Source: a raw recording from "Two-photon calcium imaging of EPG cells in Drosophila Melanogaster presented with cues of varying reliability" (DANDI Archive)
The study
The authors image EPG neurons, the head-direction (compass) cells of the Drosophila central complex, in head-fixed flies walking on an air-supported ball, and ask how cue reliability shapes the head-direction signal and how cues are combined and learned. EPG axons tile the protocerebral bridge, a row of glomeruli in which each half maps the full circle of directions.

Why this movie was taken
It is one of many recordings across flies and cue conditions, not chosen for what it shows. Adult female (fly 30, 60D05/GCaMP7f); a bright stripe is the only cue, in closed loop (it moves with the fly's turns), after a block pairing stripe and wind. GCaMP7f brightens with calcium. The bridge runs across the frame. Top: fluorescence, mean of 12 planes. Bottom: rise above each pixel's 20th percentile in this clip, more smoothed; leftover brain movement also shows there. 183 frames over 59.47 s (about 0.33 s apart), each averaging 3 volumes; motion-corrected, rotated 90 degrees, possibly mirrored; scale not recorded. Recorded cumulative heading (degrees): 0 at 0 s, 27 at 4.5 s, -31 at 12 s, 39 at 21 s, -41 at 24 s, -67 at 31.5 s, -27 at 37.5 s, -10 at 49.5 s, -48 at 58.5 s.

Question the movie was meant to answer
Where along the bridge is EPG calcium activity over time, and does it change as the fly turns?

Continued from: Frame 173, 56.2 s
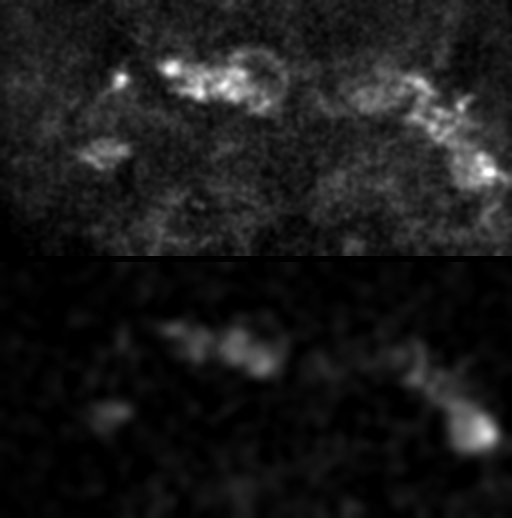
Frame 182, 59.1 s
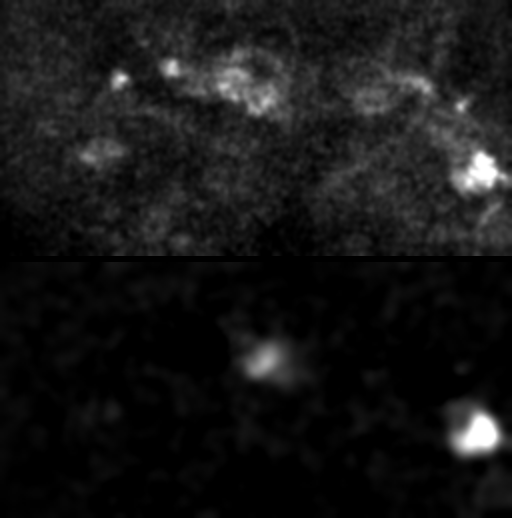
The EPG compass settles at its forward position, loosens once, then tightens into its most compact bump of this interval. By 56.9 s the second half's outer-arm glomerulus and the first half's two medial glomeruli dominate. At 57.5 s the arm dims sharply as weak calcium spreads back toward that half's medial glomeruli and laterally in the first half. By 58.2 s these sites are nearly silent and the forward bump is back. No strong backward peak forms, so either a brief swing, averaged within the frame, or weakened inhibition could explain the spread.

By 59.1 s the arm is intensely bright and the first half keeps mainly its glomerulus nearest the midline, a small forward step. Recurrent excitation and broad inhibition probably sharpen the bump. The first half's outer arm is dark, so the seam is not crossed.

Heading of -48 degrees at 58.5 s again pairs this position with negative heading, much as -41 did at 24 s, and short of the seam reached near -67. This supports a fairly stable map, despite the unexplained swings.

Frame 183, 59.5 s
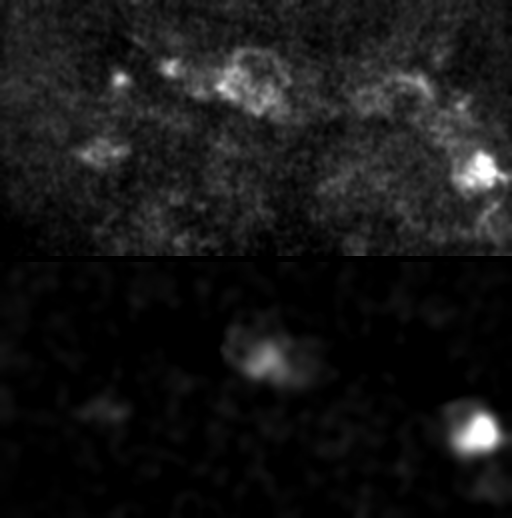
The EPG compass keeps its compact forward bump through the last 0.3 s. The second half's outer-arm glomerulus stays intensely active, near the top of the measurable range, and the first half's glomerulus nearest the midline remains its peak. Calcium around that peak spreads slightly, both toward the midline and back to its lateral neighbour, while the first half's outer arm rises very faintly. That arm could be the leading flank touching the seam, but the rise is no larger than ordinary frame-to-frame flicker and the main peaks do not move, so this is not a crossing. One frame cannot show that the state is stable.

Over the minute, the paired bumps shifted together along the bridge, and headings sampled every 1.5 s link forward positions with negative values, including the early step at 3.3 s. The match is best if the bump is taken to trail heading by about half a second. Wavering at 25.5 to 29 s, 37.5 to 41 s and 44 to 48 s came while recorded heading hardly changed; turns between samples and drift within the network both remain possible.

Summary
EPG neurons form the fly's compass: one activity bump on the ellipsoid body ring is read out as matched bumps in the two halves of the protocerebral bridge. Other work suggests that recurrent excitation and broad inhibition sustain the bump, PEN neurons shift it during turns, and visual ring neurons anchor it. The paired bumps began roughly midway along each half, in the first half's lateral pair and the other's medial glomeruli. They stepped forward and back repeatedly until about 13.7 s, briefly touching the map's seam near 12 s, then held and strengthened until about 22.5 s. A forward sweep by 24.8 s led to the seam at 30 to 32 s, where both outer arms were active. Activity nearly vanished from about 33.7 to 36.3 s, probably through lost drive, relit close to where it had faded, and slid back by 37.3 s. Afterwards the bumps swung repeatedly between a broad, less forward state and a compact forward one, holding the latter at about 47.4 to 49.3, 52.3 to 54.2 and 58.2 to 59.5 s.

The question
EPG activity usually occupied one group of neighbouring glomeruli in each half, and the two groups moved the same way along the bridge. The movie shows that the position changes as the fly turns. Forward means negative heading: bump position and the headings sampled every 1.5 s are strongly correlated (r about -0.84), and more so if the bump trails heading by about 0.5 s (r about -0.93). The backward position goes with 0 to 39 degrees, the forward one mostly with -27 to -48, and the seam with -67. Even the small step at 3.3 s follows a fall from 4 to -6. The same fly's wind-only recording shows the same direction of movement. Not every swing is explained: the bump wavered around 25.5 to 29, 37.5 to 41 and 44 to 48 s while recorded heading hardly changed. Correlation here cannot separate stripe from self-motion input, and the lag includes the response of GCaMP7f.

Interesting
First, the bump collapsed for over two seconds with no rival, while heading stayed at -49 to -48 degrees. As it fell, glomeruli it had darkened returned to resting fluorescence, as release from inhibition would predict. It returned near its old place just as the fly turned again, so the heading memory may have survived or been rebuilt from the stripe. Another fly in the dataset has a weak EPG signal while its heading is still and a strong one when it turns, and other work links bump size to rotational speed (PMC9729112). I am sure of the collapse and fairly confident that a pause in movement caused it. Forward ball speed, and a repeat in darkness, would test this.

Second, a broad bump twice tightened into a compact forward one (47.4 and 52.3 s) while summed activity hardly changed. Inhibition clearing the trailing sites could explain it, but fast turns could mimic it. I am moderately sure of the pattern. Faster imaging with full heading would separate these; weakening Δ7 output would test inhibition.

Third, displacement is uneven. Overall the bump moves roughly twice as far as the recorded heading, if neighbouring glomeruli are 45 degrees apart, yet it barely followed the slow turn from 2 to 39 degrees. The stripe map may be distorted by learning, or the compass may drift. My confidence is low, because glomeruli were placed by eye. Bump phase against dense heading, before and after pairing, would test it.

